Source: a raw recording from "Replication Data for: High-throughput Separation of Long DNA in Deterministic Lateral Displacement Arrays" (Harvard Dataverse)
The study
The authors push purified, dye-stained DNA of different lengths through PDMS micropillar arrays (deterministic lateral displacement, meant to shift larger objects sideways across the array) and vary pressure, concentration and device. There are no cells or enzymes; transport is passive.

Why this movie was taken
It is one of a series (file name: Fig. 3C, high concentration) recording where phage T4 DNA (166 kbp) leaves the array at different pressures and two concentrations. Here: 23 µg/mL in 0.26x TE, water as running buffer, plus Pluronic, 22 °C, listed pressure 3000 mbar, mean gap speed about 29 mm/s. Grey is widefield fluorescence of DNA with an intercalating YOYO dye; pillars are unstained (pitch about 18 µm, gaps 2.8 µm, row shift 1/50). The view is the outlet region, 10x, 1.6 µm/pixel; flow is inferred to run bottom to top. Sample enters along one side beside DNA-free buffer. 220 consecutive raw frames, 101.7 ms apart (exposure 100 ms), cover 9.36 to 31.64 s of a 41 s recording; flow start is unknown. Flow crosses the whole field within one exposure, so moving DNA is blurred and apparent pattern motion may be aliased. Contrast is fixed (gamma 0.7), light smoothing.

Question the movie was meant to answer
How is the DNA distributed across the array outlet at this pressure and concentration, and does that distribution change over time?

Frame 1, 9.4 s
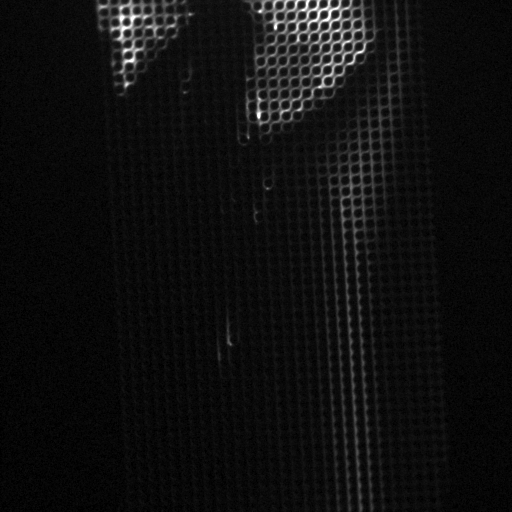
The system is purely physical: long, flexible T4 DNA coils carried by pressure-driven flow through a forest of pillars whose rows are slightly offset. Coils larger than a critical size, about 0.6 µm by the usual empirical formula for these gaps, should be bumped sideways at each row, while smaller objects follow the streamlines. T4 coils should exceed that size at rest, but at 29 mm/s they are probably stretched far faster than they can relax, so bumping may change. The experiment asks where the DNA leaves, and whether that pattern holds.

Most of the moving DNA now arrives as a stream a few gaps wide, off-centre in the array and blurred into continuous lanes, so it is still laterally concentrated near the outlet. Farther downstream this stream widens and crosses to outer columns, skirting a large oblique-edged patch where DNA fills the spaces around the pillars. A smaller patch lies near the opposite edge. These are probably retained or entangled DNA that diverts flow, though slow-moving concentrated DNA could look similar. Isolated strands drape as U shapes around upstream pillar faces with arms trailing toward the outlet, which suggests hooking and supports the inferred flow direction. One frame cannot show whether the patches grow or move.

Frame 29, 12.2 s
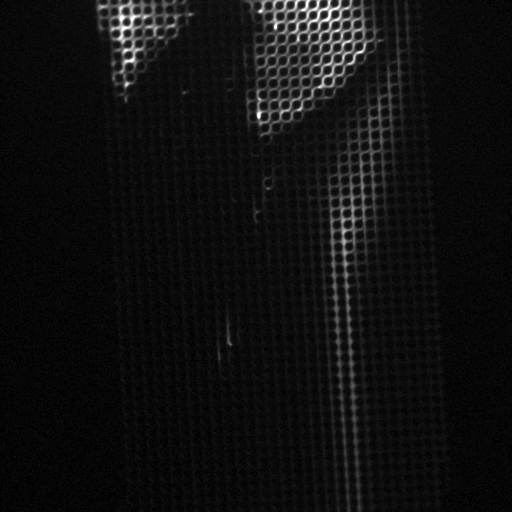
The moving DNA crosses the view as discrete waves, while the retained DNA barely changes. Twice, at about 9.7 and 11.2 s, a bright joined zone enters at the upstream end, where DNA also fills the spaces between pillar rows and links neighbouring lanes. It then steps from exposure to exposure to the bend beside the large patch at about 0.6–0.8 mm/s, tens of times slower than the DNA. The second front reaches farthest downstream on the side facing the array's middle, and bright straight lanes follow it. Between waves only fainter lanes remain. The bend itself shifts, so I would revise my earlier note: the large patch may guide the DNA beside it, but a fixed obstacle alone does not explain the bend.

Probably the stretched coils store elastic tension that disturbs the flow, since gap shear vastly outpaces coil relaxation. Concentrated DNA in other pillar arrays forms similar large-scale waves, reported to interfere with size sorting (PMC10893274). Uneven supply could also launch them.

Both patches keep their pillar-by-pillar outlines, supporting entanglement over slow passage. Exchange is mostly at their margins: a hooked strand beside the large patch's upstream tip has gone, while the smaller patch gains one at its tip.

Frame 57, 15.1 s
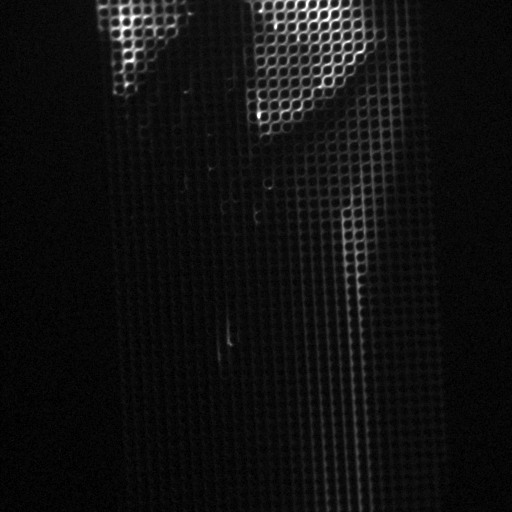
The moving DNA keeps alternating between two ways of travelling. Between waves it runs in faint, straight lanes through the gaps, spread at one point over about eight lanes; in each wave it is brighter, fills the spaces between successive pillars and joins neighbouring lanes. One wave enters about 13.0 s as a joined zone some six lanes wide, with only faint lanes ahead of it, and advances at about 0.6 mm/s to the bend by 13.7 s. Another enters about 14.3 s in the outermost lanes used so far, after which the lanes sway back toward the middle. Such sharp, slowly moving contrasts suggest dense or slowed DNA, probably because stretched coils interact elastically near their overlap concentration (roughly 20 µg/mL by my estimate), although pulsed supply remains possible.

From about 14.8 s a joined zone stands beside the large patch instead of moving on. Joined zones probably move DNA sideways: now two bright lanes, one column farther out than at 12.2 s, enter it and leave broader and nearer the array edge.

The large patches persist. DNA now loops around a pillar at the larger patch's outer corner, the smaller patch has swapped its tip strand for loops beside it, and faint new strands have hooked between them, so capture and release continue slowly.

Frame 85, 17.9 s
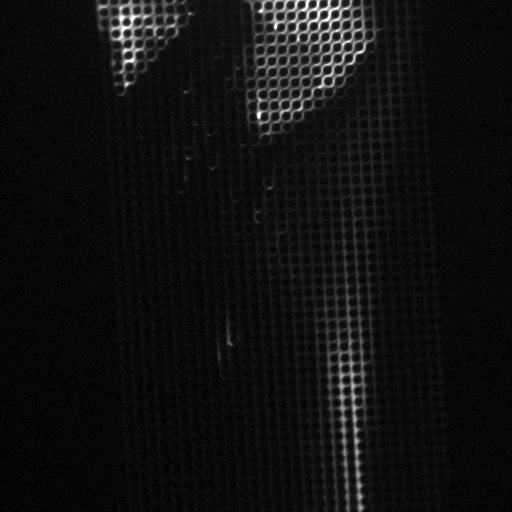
The zones that join neighbouring lanes look like waves moving through the flow rather than DNA clumps riding with it. DNA crosses the field faster than one exposure, yet a zone can have an edge only a pillar row or two long, so its edge must travel far more slowly than the DNA that passes through it. After a wave enters at about 15.6 s, joined zones follow one another so closely that the middle of the view stays filled until about 17.1 s, with faint joined DNA reaching well toward the array's middle. The last of them then sweeps downstream to the large patch, the stream thins to one or two lanes, and at 17.8 s a fresh wave enters and advances about five pillar rows per exposure.

At 17.0 s and again now, two bright lanes enter a zone, spread over about four or five lanes, and continue downstream much fainter. Probably coils build up elastic stress there, slow down and are pushed sideways. The zones appear at different places and move, and the entering stream sways by about a column, so no fixed pillar defect explains them; pulsed supply could still help trigger them.

Both patches persist, but the loop at the larger one's outer corner has detached, and some hooked strands between them have been replaced.

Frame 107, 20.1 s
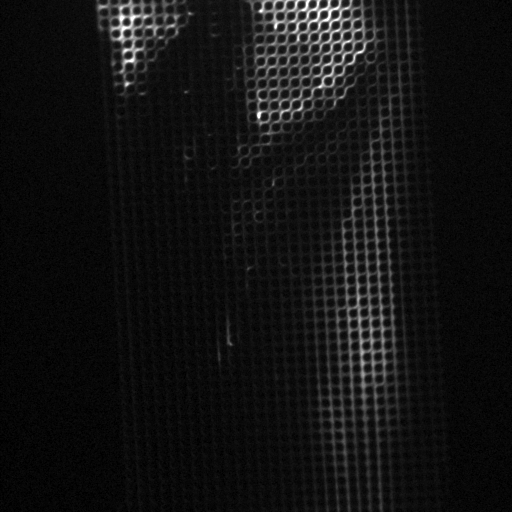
The retained DNA now spreads beyond its old margins, the first clear outward growth. From about 18.6 s, strands accumulate step by step upstream of the large patch's tip, forming chains of loops that run obliquely from pillar to pillar. DNA also fills spaces around a few more pillars along the patch's oblique edge, a loop has returned near its outer corner, and the smaller patch gains a loop or two at its tip. The large patch's interior has been gaining more quietly, with about 15% more signal than at 9.4 s, while an isolated hooked strand stays nearly constant. This gradual build-up, unlike the stream's rapid flicker, suggests capture: hooked strands probably snag passing coils and bridge to neighbouring pillars. The new chains roughly parallel the existing edge, so the patches may have grown this way, though slow-moving, aligned DNA could look similar.

The stream meanwhile carries further waves. The one that entered at 17.8 s and another from 18.6 s each travel to the bend at about 1 mm/s; a broader one enters at 19.8 s with its front spread toward the array's middle. It now fills the middle of the view, where several dim lanes feed about five bright joined ones. Whether the new chains will last is not yet clear.

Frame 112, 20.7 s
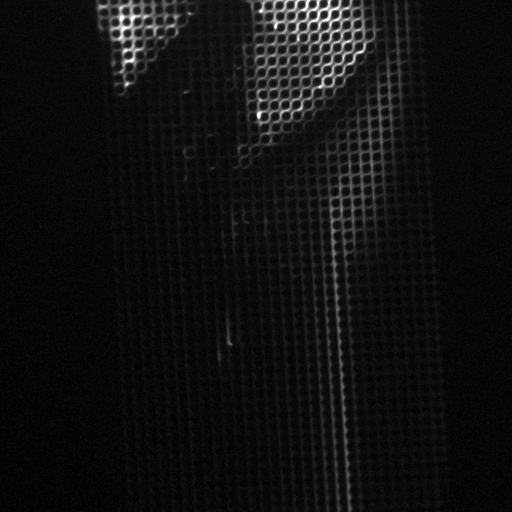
A wave passes downstream and the stream contracts behind it. Incoming DNA narrows from about five dim lanes to two bright ones over 0.5 s, gathering on the side nearer the array's middle. From 20.4 s the joined zone's upstream edge steps toward the outlet by roughly four pillar rows per frame, about 0.7 mm/s, far slower than the DNA itself. Each exposure fills almost the whole frame interval, so such a sharp edge cannot be a fast pulse seen stroboscopically. This supports a moving flow boundary rather than a clump carried at flow speed. Probably the straight lanes are a fast, ordered state, and beyond the boundary elastic stress breaks that order: DNA now fans out obliquely toward the outer columns there, beside the large patch.

The new margin chains were mostly temporary: most loops upstream have gone, the patch's oblique edge has lost its recent additions, and its outer-corner loop is gone. Only a short chain at the tip remains. Weak hooking probably reverses unless strands entangle further. Both patch cores persist, and the smaller one sheds the loops it had just gained at its tip.

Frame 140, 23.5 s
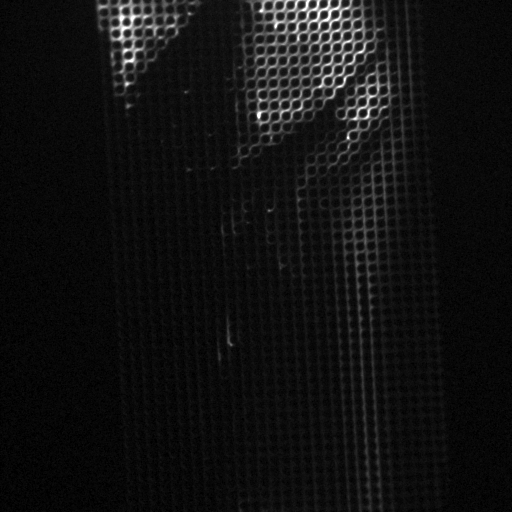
A new body of retained DNA forms in the stream's path, beside the large patch. From about 20.9 s a joined zone stands at the bend, and by 21.4 s a short oblique chain of loops appears at its downstream end, where DNA fans outward. By 22.1 s there are parallel chains, and by 23.5 s these have filled into a bright core several pillars across, with fainter chains reaching upstream and toward the array's middle. Signal there rises almost fourfold, and steadily. It starts before a wave that enters at about 22.0 s, with a broad front toward the array's middle, and arrives near 22.9 s; it continues as the incoming stream dims, so the core is accumulating DNA. Probably slowed, stretched coils snag there, bridge pillars and catch more coils. This qualifies my last note: hooking often reverses, but it can also build up quickly. Slow-moving concentrated DNA remains possible.

A dark, DNA-poor corridor separates the newcomer from the large patch, which also gains loops along the oblique edge facing it. The stream, now about three dim lanes, enters roughly two columns farther out and skirts the newcomer's outer side. The deposit may help divert it, though similar sway occurred before it formed.

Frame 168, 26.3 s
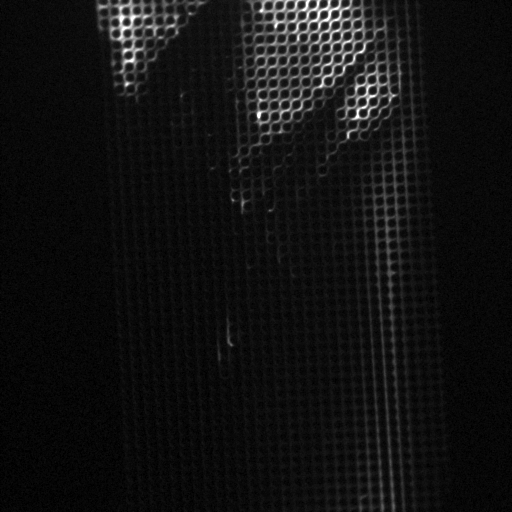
The new deposit survives and compacts, becoming a lasting retained body rather than a passing loop chain. Its fast growth ends at about 23.9 s. By 24.0 s it has shed most of its faint chains toward the array's middle, while its core stays lodged. It then gains about one column on the outer side, where the stream brushes past, and ends with bright hooked strands at that margin. Probably the lightly hooked strands slip free while those entangled around several pillars hold and snag passing coils.

The large patch abruptly loses loops along the edge facing the deposit between about 23.6 and 24.0 s, so the DNA-poor corridor remains open; later it adds loops at its outer corner and bright hooked strands upstream of its tip. Reduced DNA supply in the corridor may favour loss.

A wave enters at about 23.8 s and reaches the bend by 24.4 s, at roughly 0.8 mm/s. The stream then swings toward the middle, where a broad joined zone appears near 24.9 s, and moves outward by about four columns as that zone fades. It swung both ways with the deposit in place, which weakens my suggestion that the deposit diverts it. Upstream flow instability or a shifting inlet stream fits better.

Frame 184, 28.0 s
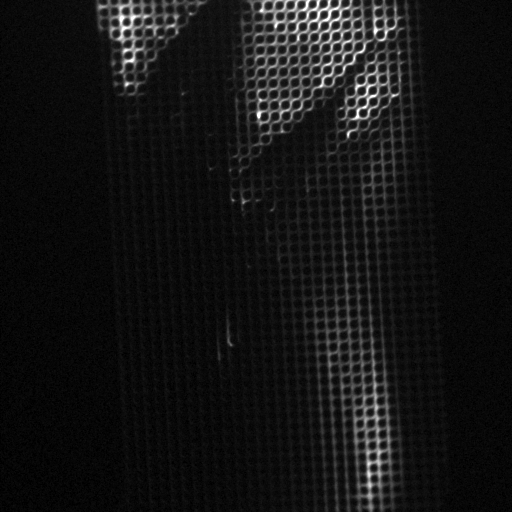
The large patch captures DNA at its outer downstream corner, closing off part of the route beside it. Loops sat there faintly; from about 26.5 s the signal climbs without pause, roughly tripling by 28.0 s, when bright U-shaped strands wrap pillars across two or three columns, downstream of the newer deposit. The stream pulses during this time but the corner does not, so the DNA is accumulating rather than merely passing. Probably the hooked strands snagged coils leaving along the deposit's flank. The deposit keeps its core but sheds its oblique upstream chain and a few outer loops, so weakly hooked DNA still slips free.

One wave crosses from 26.4 to 27.0 s at about 1 mm/s, and a stronger one enters at 27.7 s and now reaches mid-array. Between them, straight lanes briefly narrow to one bright lane and a weaker joined zone passes at 27.4 s. In both strong waves the front leads on the side facing the array's middle by a few columns, as in earlier waves, while DNA behind it bends outward near the deposit. This repeated lean suggests that the waves push DNA first one way and then the other, which simple size-based bumping would not do.

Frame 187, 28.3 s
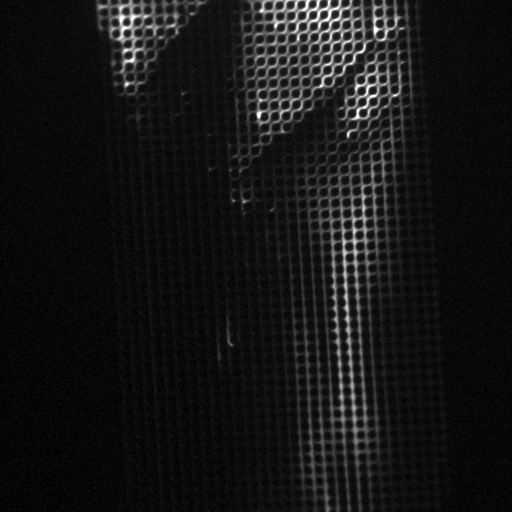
A strong wave reaches the newer deposit while a second joined zone forms behind it, leaving straight lanes between them. From 28.1 to 28.3 s, the leading zone steps toward the outlet by roughly five or six pillar rows per frame, about 1 mm/s. As in the earlier waves, this is far slower than the DNA, supporting a moving flow boundary. The trailing zone stays in nearly the same place at the upstream end until 28.2 s, then weakens and begins to move downstream, by about three rows in the last frame. Ordered and disordered flow thus coexist along the same stream.

The bright incoming lanes also move about two columns toward the array's middle. DNA bulges from the lanes into spaces between pillars, mainly on the middle-facing side, so exchange with those pockets probably persists even where lanes look straight.

Downstream, the leading zone now fans beneath the newer deposit as faint oblique loops; most may be passing DNA rather than capture. Deposit and patch cores hold, and the U-shaped strands at the large patch's outer corner keep brightening, supporting retention.

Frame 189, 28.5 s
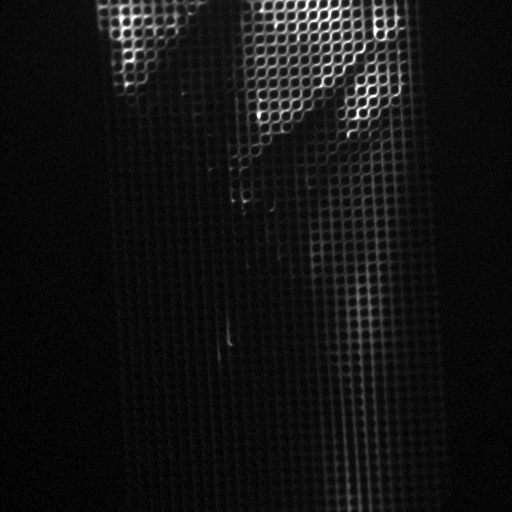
The leading wave runs out beside the deposit and the trailing one follows it, so the stream drains in their wake. At 28.4 s the leading zone is brightest just upstream of the deposit, and the second has moved to mid-array and nearly caught up, so joined flow spans most of the route although only two thinner, dimmer lanes feed it. By 28.5 s the leading zone's DNA has faded into a faint mesh about eight lanes wide, while the second remains as a dim joined stretch mid-array. DNA thus appears where the waves are, not simply where the inflow is strongest at that moment, which fits slowed coils carried along in joined flow. However, each exposure could blend several states.

The upstream zone was less fixed than I suggested: it steps toward the outlet by roughly four to seven rows per frame, as the leading one did, so it is better read as a second, weaker wave. The feeding lanes also shift roughly two columns outward, so the inlet stream itself probably sways.

The faint loops upstream of the deposit dim with the stream, supporting passing DNA over capture. Deposit and patch cores, and the U-shaped strands, stay bright as supply falls, strengthening the case that they are retained.

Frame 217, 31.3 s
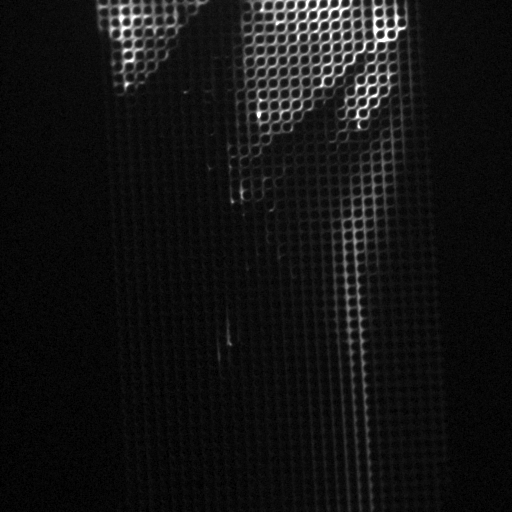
The large patch secures its hold at the outer downstream corner while the newer deposit beside it shrinks. The corner's U-shaped strands thicken and brighten steadily, by about half, and DNA now wraps a pillar one column farther out. They persisted through two near-drainings of the stream, further support for retention; probably entangled strands keep snagging passing coils. The large patch's interior also gains signal. The deposit loses its outermost strands, about one column, in a single step near 29.4 s, and most of its upstream chain, leaving a narrower but still bright core. Loosely hooked DNA thus probably slips away where the stream grazes it.

The stream nearly empties around 29.2 s and 30.4 s, each time just before a wave. A joined zone appears at the upstream end, at 29.4 s and again from 30.4 s, then travels downstream to the bend at about 0.6–0.7 mm/s, with bright lanes behind it. Joined flow may hold coils back and starve the array ahead of it, although varying supply could do the same. By 31.3 s two lanes dominate, two or three columns nearer the middle than at 29.4 s, and fan outward beside the deposit, so the outlet distribution has not settled.

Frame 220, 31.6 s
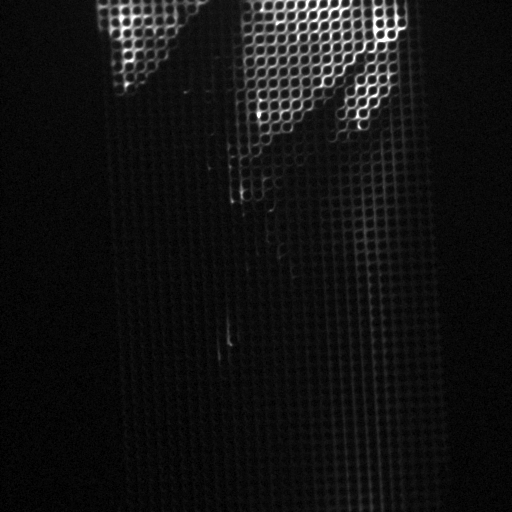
The moving DNA drains again behind the last wave, while the retained DNA holds. Over 0.3 s the inflow fades from two dominant lanes with dimmer neighbours to several faint lanes, the strongest about one column farther out at mid-array. The joined zone at the bend, upstream of the deposit, stays near the same place and remains brighter than its feeding lanes until 31.5 s, then fades too. This order supports slowed coils lingering in joined flow after supply drops. Earlier waves were also preceded by a nearly empty stream, but no new joined zone has clearly entered, so holding back of DNA upstream and a fall in supply cannot be told apart here.

Both patches, the newer deposit and the outer-corner strands remain bright, with only slight loop rearrangement, confirming that their signal does not need continuing inflow. The recording therefore ends with an outlet distribution that has two parts: long-lived, probably entangled deposits and an unsteady stream, crossed by waves, that has not settled.

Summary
Pressure-driven flow carries long T4 DNA through offset pillar rows. Coils are probably stretched faster than they can relax, so elastic stress, hooking and entanglement may matter as much as size-based bumping. The moving DNA forms an off-centre stream crossed by waves: about thirteen strong ones enter in 22 s, at irregular intervals of roughly 1–2.6 s. In each wave DNA fills the spaces between successive pillars and joins neighbouring lanes; between waves it runs in faint, straight lanes. Waves move toward the outlet at about 0.4–1.1 mm/s, tens of times slower than the DNA, so they are moving flow states rather than clumps carried at flow speed. The stream sways by several columns and nearly empties around 29.2, 30.4 and 31.6 s.

A second population stays put and grows. The large patch's interior gains nearly 40% in signal while an isolated hooked strand stays nearly constant. Early loop chains mostly vanish by 20.7 s, but others, from 21.4 s, build a new deposit that levels off near 23.9 s and later compacts. From about 26.5 s to the end, DNA accumulates steadily at the large patch's outer downstream corner. These bodies stay bright as the stream fades, which supports retention by entanglement.

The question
The movie answers this partly. At this pressure and concentration, moving DNA leaves mainly through an off-centre stream toward the array's outer side, beside large retained patches: upstream of them, half the time-averaged signal lies within about six columns, while fainter DNA spans much of the array. The distribution changes over time. Passing waves brighten, widen and shift the stream, and retained DNA increases beside the large patch (23.5 and 31.6 s). It does not settle. Brightness mixes concentration with residence time, so the patches cannot be read as DNA output. Companion recordings of low-concentration DNA at 2000 mbar, and nominally high-concentration DNA at 50 and 500 mbar, show no comparable joined waves or large oblique patches, and at 50 mbar DNA lies mainly in the opposite half of the view. This points to pressure and concentration acting together, but buffer or concentration also differs or is uncertain in some, and the inlet and flow start are not shown, so neither the cause nor any displacement efficiency can be established.

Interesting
1. DNA deposits may seed their own growth. The new deposit appears as oblique loop chains (21.4–23.5 s), and the corner strands brighten without pause from 26.5 s while the stream pulses. Snagged coils probably bridge pillars and catch others. I am fairly confident of retention, less of entanglement. Switching to DNA-free buffer, stopping the flow, or adding sparse DNA with a second dye would test both.

2. Direction is built into both populations. The patches and the deposit share similarly leaning oblique edges, while wave fronts lean the other way, leading on the side facing the array's middle by roughly 0.1–0.4 s. The array's tilt or an elastic flow pattern might set this. The leans are clear, the cause uncertain. A mirrored row shift or an unshifted array would separate these explanations.

3. The waves can be followed through several consecutive exposures, and their edges stay sharp although each exposure fills nearly the whole frame interval, so their slow motion is not an aliasing effect. Concentrated λ-DNA in other pillar arrays forms large-scale waves attributed to viscoelastic flow, reported to interfere with DNA sorting (PMC10893274, PMC10603618). Kilohertz imaging with tracer beads, simultaneous inlet imaging, and changes in viscosity or DNA length would distinguish elastic instability from pulsed supply.

